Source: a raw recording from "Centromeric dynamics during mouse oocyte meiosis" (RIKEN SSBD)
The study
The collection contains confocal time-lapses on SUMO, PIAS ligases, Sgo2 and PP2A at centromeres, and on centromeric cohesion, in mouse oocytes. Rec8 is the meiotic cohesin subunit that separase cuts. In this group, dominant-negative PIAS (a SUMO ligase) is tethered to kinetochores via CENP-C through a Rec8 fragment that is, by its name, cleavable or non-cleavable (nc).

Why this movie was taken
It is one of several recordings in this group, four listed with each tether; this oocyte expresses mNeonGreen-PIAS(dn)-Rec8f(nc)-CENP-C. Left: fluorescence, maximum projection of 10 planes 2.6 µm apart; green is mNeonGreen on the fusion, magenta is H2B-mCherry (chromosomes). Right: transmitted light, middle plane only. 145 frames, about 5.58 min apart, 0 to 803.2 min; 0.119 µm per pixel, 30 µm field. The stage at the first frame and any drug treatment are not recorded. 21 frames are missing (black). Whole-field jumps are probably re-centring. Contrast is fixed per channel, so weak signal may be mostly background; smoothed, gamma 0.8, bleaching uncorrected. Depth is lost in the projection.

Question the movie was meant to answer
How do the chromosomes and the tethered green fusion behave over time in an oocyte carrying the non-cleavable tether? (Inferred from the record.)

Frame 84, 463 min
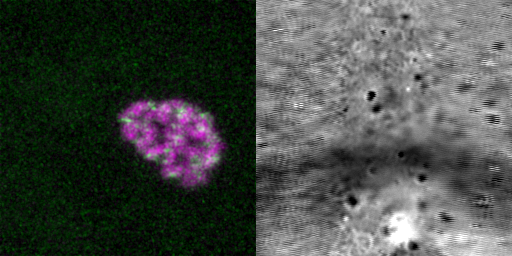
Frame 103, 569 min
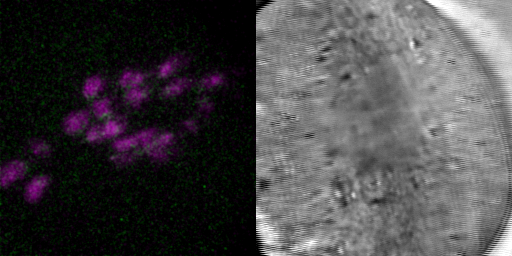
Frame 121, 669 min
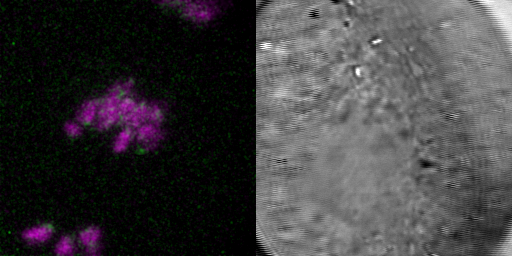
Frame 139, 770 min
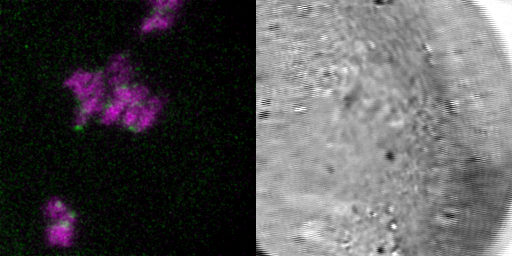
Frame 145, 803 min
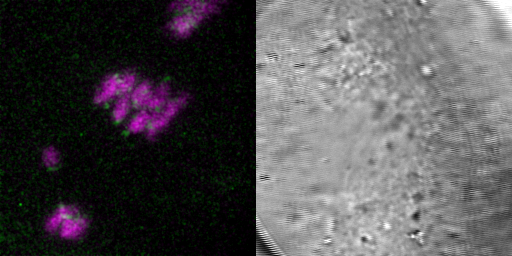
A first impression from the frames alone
Persistent outlying chromosome groups toward both presumed poles in meiosis II, with a plate between them. Frames show a central mass, about three chromosomes 15-16 µm away on one side, and a second group about 11 µm or more away on the opposite side that seems to leave the array at about 591-619 min. All lie inside one cell margin and stay apart for three hours. A normal meiosis II set should gather on one plate. Inference: poor sister bi-orientation, weakened centromeric cohesion giving single chromatids, or an asymmetric spindle. The other non-cleavable oocyte examined also had outlying chromosomes and the two cleavable ones did not, but that sample is very small.

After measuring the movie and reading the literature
Stranded chromosomes, but in the small daughter cell
In one recording, groups of chromosomes stay stranded on both sides of a central plate for three hours, but the camera had moved to what looks like the small discarded daughter cell (an enlarged polar body), so this is weak evidence about the egg itself.

What could not be tested comes first: there is no spindle marker, no depth, no chromosome count, and no control recording of the same small daughter. Cause is therefore open.

The pattern itself is real in this one cell. From 619 to 803 min a central chromosome plate is flanked by a lower group in 29 of 29 segmentable frames and an upper group in 28 of 29, together 30-48% of projected chromosome area. The lower group lies about 14-17 µm from the plate centroid and the upper about 10-15 µm. The upper group was still a stream joined to the array at 591 min; its departure falls in four missing frames. A maximum projection cannot invent lateral separation, but it shortens distances, merges bodies and could superimpose a cell above or below. The missing frames hide only the moment of separation. No averaging in time is involved.

What changes the meaning is the cell. After anaphase I the recording followed one chromosome set, then crossed a boundary to the other. The second cell is about 33-38 µm across by loose edge fits and about 36 µm wide in a mosaic, about half a normal mouse oocyte (established knowledge). I infer an enlarged first polar body at about 80%; its sister could not be sized.

By eye, in three frames, most lower bodies carry kinetochore signal facing the plate, while a late stray body carries it on the far side. That fits chromosomes parked near or beyond a pole and one moving towards it, so failed bi-orientation is the likely immediate cause, but this is inference. Body areas did not separate single chromatids from paired ones.

Evidence against a purely polar-body reading: non-cleavable L10 has outlying bodies in 42/75 frames and on opposite sides in 24/75. Non-cleavable L1 has 14/81 and L12 2/66, while cleavable L52 has 0/43 and L38 1/35. The direction suits a tether effect, but the non-cleavable range is wide, L12 is threshold-dependent (14/61 at the lowest), some border bodies may belong to sister cells, and only two cleavable movies were opened. L38 also had outliers that regathered.

The likely source paper was not readable. A paper I opened, PMC12436617, cites it for SUMO and PIAS maintaining pericentromeric cohesin after anaphase I, so weakened cohesion is the expected egg phenotype. What remains new is one descriptive case in a probable polar body. Observation confirmed, interpretation partly supported, low interest.

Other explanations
1. Loss of centromeric cohesion from persistent dominant-negative PIAS, giving single chromatids that cannot bi-orient. About 45% as a contributor (can coexist). For: purpose of the construct; a citing paper says PIAS/SUMO maintains pericentromeric cohesin after anaphase I; outliers in 3 of 3 other non-cleavable movies, lasting in L10 and, as one body per sampled frame, L1; cleavable L52 0/43. Against: a paired-looking lower clump; L12 only 2/66; half-max body areas do not separate the movies (medians main 3.45, L10 2.5, L1 2.6, L52 2.95 µm²), a test with no known-chromatid positive control, so it neither supports nor excludes.
2. The followed cell is the egg or a roughly equal daughter, and this is an egg phenotype. About 20%. For: sister cell not sized. Against: about 36 µm outline.
3. Stranded bodies lie in another cell above or below, superimposed by projection. About 5%. For: transmitted light is one plane only. Against: the upper group streams from the array at frames 105-107.
4. Slow prometaphase II. About 10%. For: cleavable L38 has brief outliers at frames 117-122 that regather by frame 125. Against: 184 min here.
5. Phototoxicity or polar body degeneration. About 15% as a contributor, untested.

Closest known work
Nearest opened: PMC12436617 (passages). It cites Ding et al. 2018 for SUMO/PIAS maintaining pericentromeric cohesin after anaphase I and itself reports single sister chromatids when separase stays active. Same: cohesin loss between the divisions. Differs: other manipulation, no stranding in a polar-body-sized cell.
PMC8629431 (passages opened): separase cleavage of centromeric REC8 converts kinetochores from co- to bi-orientation. Same: failed bi-orientation as a possible cause. Differs: no PIAS.
PMC8013787 (passages opened): dyads become single chromatids on activation of meiosis II oocytes. Differs: normal deprotection.
PMC5454377 (not opened, abstract): premature sister separation in meiosis II with age.
PMC3179692 (not opened, abstract): polar bodies described as destined for apoptosis.
Left as new: one descriptive case of lasting two-sided stranding around a plate in a probable first polar body. Two searches found no such description, which is a thin search.

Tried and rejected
My earlier statement that no other movie shows lasting groups on both sides was wrong for repeated opposite-side bodies: L10 has them in 24/75 frames. Green background as a cell marker is withdrawn. RANSAC circle fits locked onto cytoplasmic texture. Corner-edge fits have median residuals of 5-14 px and are loose; the mosaic supports them but is registered on moving chromosomes. Green-edge circles on short arcs were unstable (for example 82 µm at main frame 112), so no sizes are claimed for other movies. Body area did not discriminate. The first mosaic attempt failed on a library argument. The attempt to size the sister cell failed.

